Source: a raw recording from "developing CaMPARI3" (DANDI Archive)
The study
CaMPARI is a fluorescent calcium sensor that violet light converts permanently from green to red while calcium is high. It also dims reversibly on binding calcium, so active neurons get darker (opposite to GCaMP). To develop CaMPARI3, the authors expressed CaMPARI1 and candidate variants in mice and compared them by two-photon imaging of living visual cortex.

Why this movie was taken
It is one of many such recordings. Mouse phpV7-7 (P60) received CaMPARI1 variant 7 by retro-orbital injection of a PHP.N-capsid virus. Imaging was at 950 nm, 90 µm deep by the recording's name, during visual stimulation whose type and timing are not stored. Left: fluorescence. Right: same area, fall below each pixel's 85th percentile in noise units (1 black, 13 white), so dimming looks white. 150 frames, 0.4 s apart, 0-59.6 s; each averages 12 raw frames (1-1800 of 9640, the start of the recording). A 172x172 px crop of a 512x512 field, enlarged 2-fold and smoothed; scale unknown. Crop and excerpt were placed to include the clearest local dip in the authors' traces, so not a random sample. Motion and bleaching are uncorrected; flickering mottle is noise, and movement, bleaching, stray light or vessel shadows can also show.

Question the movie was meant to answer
Does the variant's fluorescence change during visual stimulation in living cortex, and if so where, when and how strongly?

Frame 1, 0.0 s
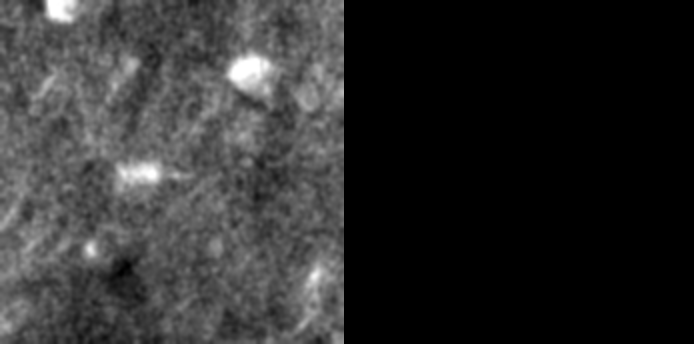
At 90 µm, this patch of visual cortex probably lies near the border of layers 1 and 2, where sparse cell bodies sit among dendrites and axons that carry visual and feedback input. CaMPARI variant 7 brightens two compact, probably neuronal cell bodies, one cut by the edge of the crop. Between them and the opposite edge, an elongated structure tapers into a thin process, perhaps a small soma or a thick dendrite. Fine oblique neurites cross a dim, grainy neuropil, and a dark patch may be a vessel or simply unlabelled tissue.

When a neuron fires, calcium enters through voltage-gated channels and, at synapses, NMDA receptors. In CaMPARI, calcium-loaded calmodulin binds its partner peptide and changes the chromophore's surroundings, so the unconverted green form dims, then recovers as pumps and exchangers clear the calcium. Dimming should therefore mark activity, and the test is whether visual drive produces it here.

For now, the cells show no detectable calcium-linked dimming: the map is black throughout, so the sensor sits near the upper part of its own range. This fits low calcium, but cannot prove silence, because unbleached sensor would also favour a bright start. Resting brightness reflects expression and focus as well as calcium.

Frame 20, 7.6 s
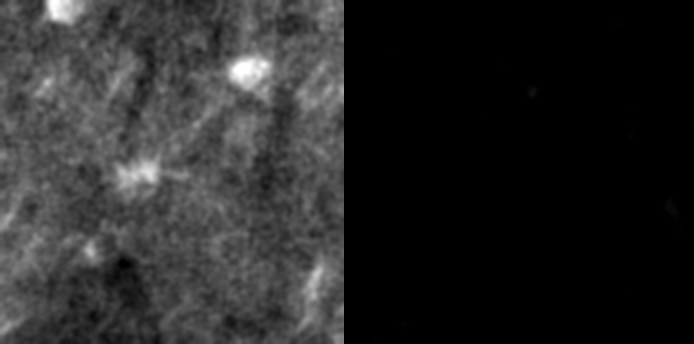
The labelled cells still give no convincing sign of a calcium rise, but the whole patch has begun to fade. Over 7.6 s the neuropil loses about 4-5% of its recorded light, the compact somata slightly more and the elongated soma's band about 9%. Variant 7 is being imaged from the very start of the recording, so bleaching or light-driven dimming of the resting sensor probably explains most of this. The map stays almost black because its baseline comes largely from these bright early seconds, so it cannot exclude small early responses. Silence or sparse firing would look the same.

The elongated soma does not fade smoothly. Its band dims by about 2 s and partly recovers by 4 s, while the process leaving it loses much of its contrast and an oblique neurite toward the compact soma becomes easier to follow. Calcium-bound sensor would not make one neurite clearer as another fades, so a slight shift of the brain through the focal plane is likelier. A fainter rounded part beside the bright band favours a soma over a thick dendrite, with the thin process leaving it.

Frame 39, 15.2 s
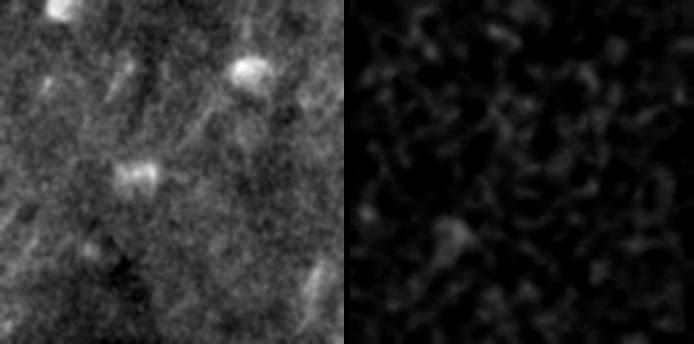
A small area at the margin of the dark patch loses fluorescence far faster than the fading tissue around it. The bright spot there, perhaps a neurite or the edge of a cell, falls by about 19% between 7.6 and 12.0 s, while the neuropil falls by about 4%. The map marks two faint spots at 10.0 s, which merge by 11.2 s and persist in changing shape to 15.2 s. By then the spot has partly recovered, but the tissue between it and the dark patch has not.

Sustained calcium entry could quench the sensor in such a process. However, the dark zone also pushes a narrow tongue toward the spot, and calcium should not redraw a tissue boundary. A vessel widening or casting a changed shadow, or a small focal shift, is therefore at least as likely. In other cortex, active neurons and astrocytes dilate arterioles within seconds, but the frames do not show that here.

A faint rounded profile just beneath the compact soma, perhaps an out-of-focus cell body, dims with the spot at 11.2-12.4 s and has partly recovered by 15 s. A burst of spikes could do this, but two neighbours fading together while a boundary moves also fits displacement. The compact soma loses about 8% over the interval without a separate dip, much as bleaching would produce.

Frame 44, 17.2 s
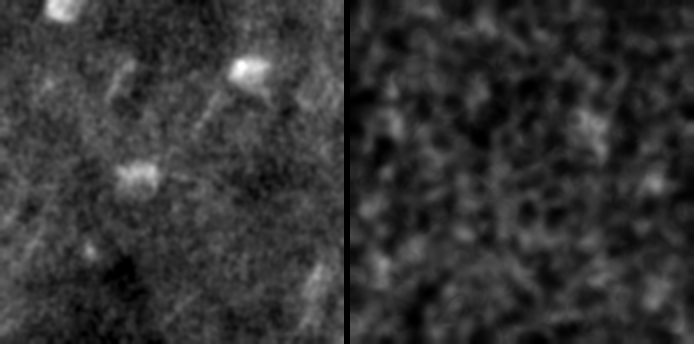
The whole patch, not only the neuropil, now loses fluorescence. The map begins to fill at about 16.0 s and is diffusely grey by 17.2 s as the neuropil falls by about 3%, too quickly for bleaching alone. Most labelled cells share the fall: the elongated soma and the edge-cut soma lose 3-4%, the compact soma about 1%, and the dark patch nearly 3%.

Visual drive could lower the neuropil if many fine dendrites and axons took up calcium together, and their blurred light would reach the dark patch too. A loss spread so evenly over bright and dark tissue, however, favours a change in the light reaching or leaving the plane. In two-photon imaging of mouse visual cortex, drifting gratings lowered the population signal even of calcium-insensitive GFP, probably because vessels changed calibre (PMC12119086). Absorption by blood in vessels above is therefore a possible, unproven cause here. Sideways movement is negligible, although the oblique neurite becomes a sharper segment, so some focal shift accompanies the fall.

The faint profile beneath the compact soma loses about 7%, more than its surroundings. It is a candidate for a local calcium rise, though leaving focus would look the same.

The earlier mark beside the dark patch is largely gone by 16.0 s as the tongue retracts and the spot sharpens. That favours displacement over sustained calcium entry there, although the spot has not regained its first brightness.

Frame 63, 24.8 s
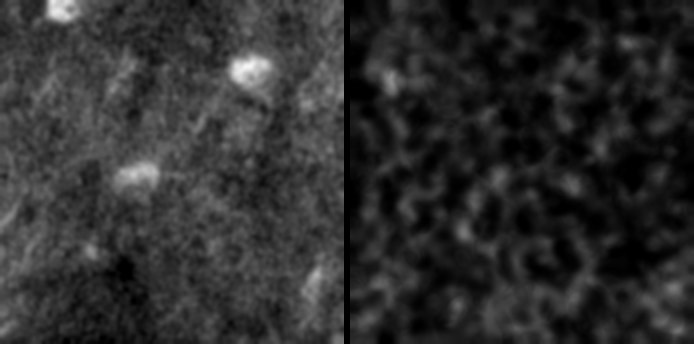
One faint rounded profile, just beneath the compact soma, now gives the best cell-shaped candidate for a calcium transient so far. The field-wide fall reaches its lowest point at about 18.0 s and largely recovers by 20.4 s, yet the profile stays dim to 20.8 s, about 5-6% below what the field predicts, and regains its brightness by about 24 s. That delay argues against a field-wide brightness change alone. If this is an out-of-focus cell body, a burst of spikes could have loaded it with calcium, with recovery reflecting both calcium clearance and its release from the sensor.

The compact soma cut by the edge also dips briefly. It falls from 426 to 405 recorded units between 17.2 and 18.8 s and is back above its earlier level by 20.0 s. Its visible part dims evenly without sliding sideways, so a short calcium rise is possible. The other compact soma dips only about 3% near 20 s, no more than ordinary tissue fluctuates.

Focus still competes with both readings, because the oblique neurite is clearest at about 18-19 s and the process leaving the elongated soma at about 21 s. In other work, cell bodies about 10 µm across change little with axial shifts of a few microns (PMC7318612), but a profile already out of focus has no such protection. The link to visual drive is untested without stimulus times.

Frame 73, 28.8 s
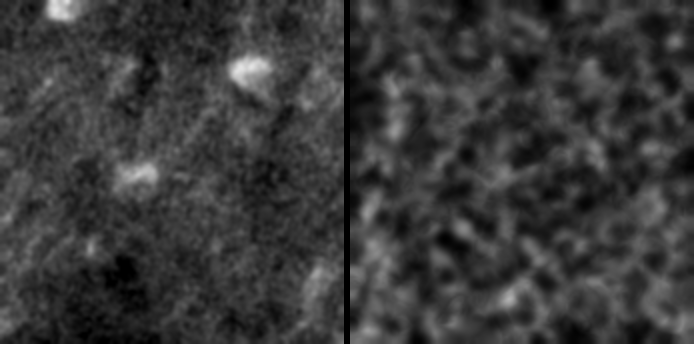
The whole field loses a little fluorescence again, but no labelled cell shows a new calcium transient. The neuropil falls by about 2% between 24.8 and 28.8 s, and the map goes from mostly black to a weak, patchy grey. This fall is slower and shallower than the one at 16-18 s, and it outlines no soma or dendritic tree. Many small calcium signals in fine processes could add up this way, but continuing bleaching or a gradual focal drift explains it as well. Drift is supported by the elongated soma's bright band becoming narrower and more uneven.

The compact soma brightens by a few per cent around 27.6 s and falls back by 28.8 s. A rise is the opposite of a calcium signal in this sensor, so small changes of this size in a bright cell probably reflect movement.

The candidate cell beneath the compact soma keeps its recovered brightness throughout, without repeating its strong dip. If that earlier dip was calcium, it has not recurred here.

A weak mark beside an oblique neurite recurs through most of the interval but changes position and shape, so displacement is likelier than sustained calcium entry.

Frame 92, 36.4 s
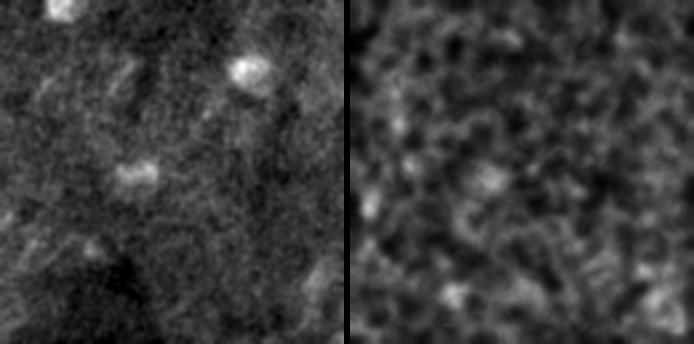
The map now picks out the elongated soma, but the cell itself shows no clear calcium-linked dip. Its place brightens slightly at 34.0 s, forms a compact spot at 35.2 s and remains weaker at 36.4 s. Over the interval the whole soma loses only about 2%, compared with about 1% in the neuropil. The map measures loss from each point's brighter early level, so a cell that has faded somewhat more since the start, here about 17% against 15% for the compact somata, can rise above the mottle without a new event. Bleaching of the resting sensor is therefore a sufficient explanation, and a small calcium rise cannot be separated from it.

The part that does change is the fainter rounded region, which drops by about 3% between 33 and 35 s while the bright band barely follows. Calcium spreading through a soma should dim both parts, so a small focal shift is likelier.

The dark patch looks darker because the tissue fades, but its outline relative to the neuropil has not broadened, so these frames give no sign of a vessel dilating.

The faint profile beneath the compact soma is slightly brighter than its trend near 30 s and does not repeat its dip.

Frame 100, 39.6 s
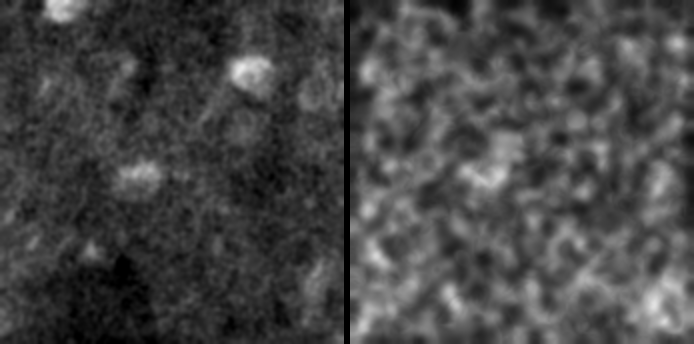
The whole field fades further, and the elongated soma does not dim more than the cells around it. Between 36.4 and 39.6 s the neuropil and this soma each lose nearly 2%, while the compact somata lose about 3%. The map still marks the elongated soma, as a compact spot, then a streak at 37.6-38.0 s, then a patch that spreads toward the compact soma by 39.2-39.6 s. Calcium confined to this soma would not quench sensor in neighbouring tissue. The band's end away from the process fades slightly more from 38.4 s, while the rounded part keeps its brightness. A changed optical section on top of accumulated bleaching explains this better than sustained calcium, although a small calcium signal could be hidden within it.

Neighbouring cells give no separate response. A ring-shaped profile beside the compact soma, present since the start, is easy to see at 37.6-39.6 s without brightening or dimming clearly; it is probably a cell body whose nucleus holds less sensor. The faint profile beneath the compact soma also remains visible, with no dip.

The broad grey on the map by 39.2-39.6 s follows no dendritic tree and includes the bright somata, so slow bleaching or a change in light over the field is likelier than many active fine processes.

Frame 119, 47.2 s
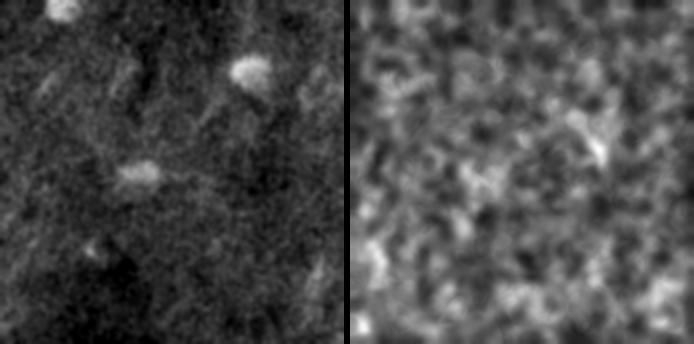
The faint profile beneath the compact soma dims again, but this is weak evidence for a second calcium transient. It brightens slightly until about 46 s, then falls by about 6% by 47.2 s while the neuropil loses less than 1%, and a bright streak crosses its place on the map. A burst of spikes could quench the sensor this quickly. The fall, however, mostly reverses that brightening and leaves the profile only 1-2% below its expected level, no more than ordinary tissue fluctuates, and the streak fills only part of the presumed soma.

The elongated soma changes part by part. The end nearer its process dims at about 42.4 s, the rounded part at 43.2 s, and the opposite end is relatively bright by 45.2 s. Calcium in one soma should dim these parts together, so changing focus still explains the map's recurring mark better. By 47.2 s the rounded part is faint beside a compact band.

Around 40-41 s the neuropil and both compact somata dip together by a few per cent and recover by about 42 s. The mark on the compact soma at 40.8 s belongs to this brief field-wide fall, so it does not count as a response of that cell.

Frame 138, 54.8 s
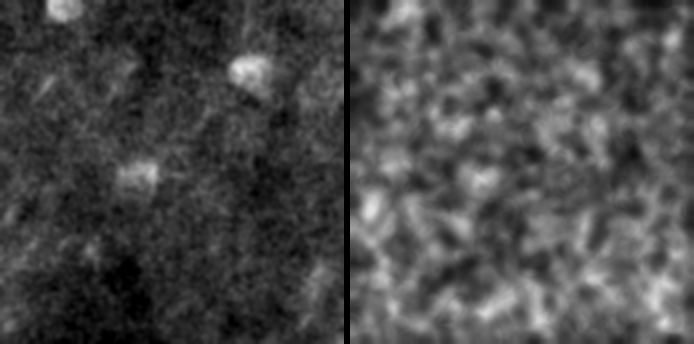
The elongated soma gives its strongest mark on the map, but only one part of the cell dims. Its bright band falls by about 4%, most at the end away from the process, reaches its lowest point at 49.2 s and recovers most of that by 51.2 s. Over the same two seconds the rounded part grows slightly brighter, by about 2%. Calcium entering during a burst should quench the sensor in both parts, so a shift of the optical section is the better reading; the oblique neurite also sharpens at about 50 s. The bar left on the map to 52.4 s is partly the cell's accumulated bleaching.

A shallow fall of 1-2% then crosses the whole field at 50.0-50.8 s and recovers by 52 s. The ring-shaped profile joins it, and the spot beside the dark patch loses about 10% from 47.2 to 50.8 s before partly recovering. As at 16-18 s, light or blood absorption over the field would do this at least as well as calcium in many processes. The compact soma is a few per cent low from 48.4 to 52.0 s, covering this fall, and brightens again by 54 s, so its shifting partial marks are not convincing spiking.

The profile beneath it stays low without recovering by 54.8 s, which weakens the case for a brief second transient at 47.2 s.

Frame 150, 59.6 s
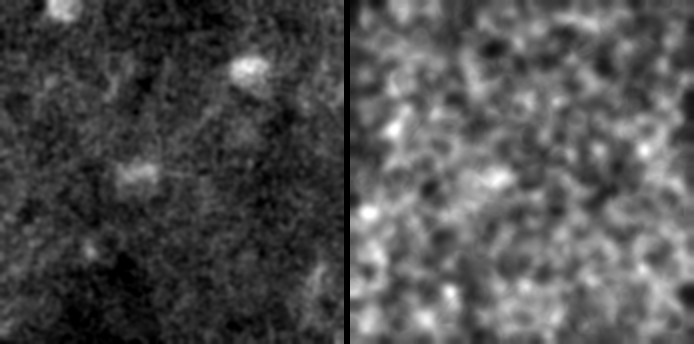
The neuropil holds nearly steady to the end of the excerpt, and no cell adds a convincing calcium transient. The map stays grey because the tissue remains below its early brightness, having lost about 15% since the start; the loss was fastest at first and has now almost levelled off, as bleaching or light adaptation of the sensor would produce. The elongated soma's mark weakens and spreads from 56.4 s, is lost among its surroundings by 58.8 s, then returns at 59.6 s. Its rounded part is clear at 58.8 s and fades by a few per cent at 59.6 s, so focal movement is again at least as likely as a new burst of spikes.

The compact soma no longer stands out on the map by 59.6 s. The profile beneath it brightens by about 5% and is clear again, so its earlier fading was reversible. The margin of the dark patch, which had stayed dim since about 12 s, also brightens for a second or two near 57 s. Its loss was therefore at least partly displacement or shadow rather than bleaching.

Variant 7 has shown only local candidates: the spot beside the dark patch at 10-15 s, the profile beneath the compact soma at 17-21 s, and more briefly the edge-cut soma near 18.8 s. Without stimulus times, motion correction or a static reference, none can be assigned to visually driven calcium.

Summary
In CaMPARI variant 7, calcium entering an active neuron binds calmodulin and dims the green form; fluorescence recovers as calcium is cleared. At 0 s, two bright compact somata, an elongated soma with a fine process and oblique neurites stood out from the neuropil. The largest change was a slow loss shared by everything: about 15% of recorded light from the neuropil and 17-20% from the bright cells, over half of it by 12 s, most likely bleaching or light-driven dimming. A spot beside the dark patch lost about 19% between 7.6 and 12.0 s as a dark tongue reached toward it. A faint profile beneath the compact soma, probably an out-of-focus cell body, dipped with it at about 12 s. At 16-18 s the whole field fell by about 4% and largely recovered by 20.4 s; the faint profile stayed dim until 20.8 s, and the edge-cut soma dipped briefly near 18.8 s. Shallower field-wide falls came near 40 and 50 s. The elongated soma never dimmed as a whole beyond the fading around it; its strongest mark, at 49.2 s, came as its band dimmed and its rounded part brightened, which fits a shift in focus.

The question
The movie answers only partly. Fluorescence does change, but the frames do not establish a response to visual stimulation. The best candidates are the spot beside the dark patch (10-15 s), the profile beneath the compact soma (17.2-20.8 s) and, more briefly, the edge-cut soma (18.8 s). Once the shared fade is allowed for, they dip by about 12%, 6% and 6% of recorded light, which includes background and so understates the true fraction. In other work, CaMPARI1 neurons in mouse visual cortex fell by about 10% (median) during gratings (PMC9871923), so a real response could be this small. In another recording from this mouse, 110 µm deep, a soma dipped by about 6% on the same measure while its field stayed nearly flat, a cleaner candidate than any here. The other compact soma never dims convincingly, which could mean silence, sparse firing or poor detection. Without stimulus times, motion correction or a calcium-insensitive reference, calcium cannot be separated from focus and light loss. The crop was also chosen for its clearest dip, so it cannot show how common responses are.

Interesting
1. The brightest somata look filled, whereas a ring-shaped profile lies beside one throughout. The ring probably excludes sensor from its nucleus. In other work, nucleus-filled neurons expressing the related indicator GCaMP6m responded less (PMC9699699). Confidence is low, because optical section alone could differ. Z-stacks with a nuclear stain, and responses compared with expression level, would test it.

2. The whole field, including the dark patch, dipped at 16-18 s and again, more weakly, near 40 and 50 s. Gratings lower even calcium-insensitive GFP in this cortex, probably as vessels change calibre (PMC12119086), so these falls could follow blood volume rather than sensor calcium. That they are field-wide is well supported; the vascular cause is a guess. A static second fluorophore and stimulus times would separate the two.

3. The faint profile's dips did not track how clearly nearby processes showed over the whole minute, although one oblique neurite was sharpest during the 18-20 s dip. Focus alone is therefore not proven to drive that dip. Confidence is moderate. Imaging several planes at once would show whether the cell dims at every depth.

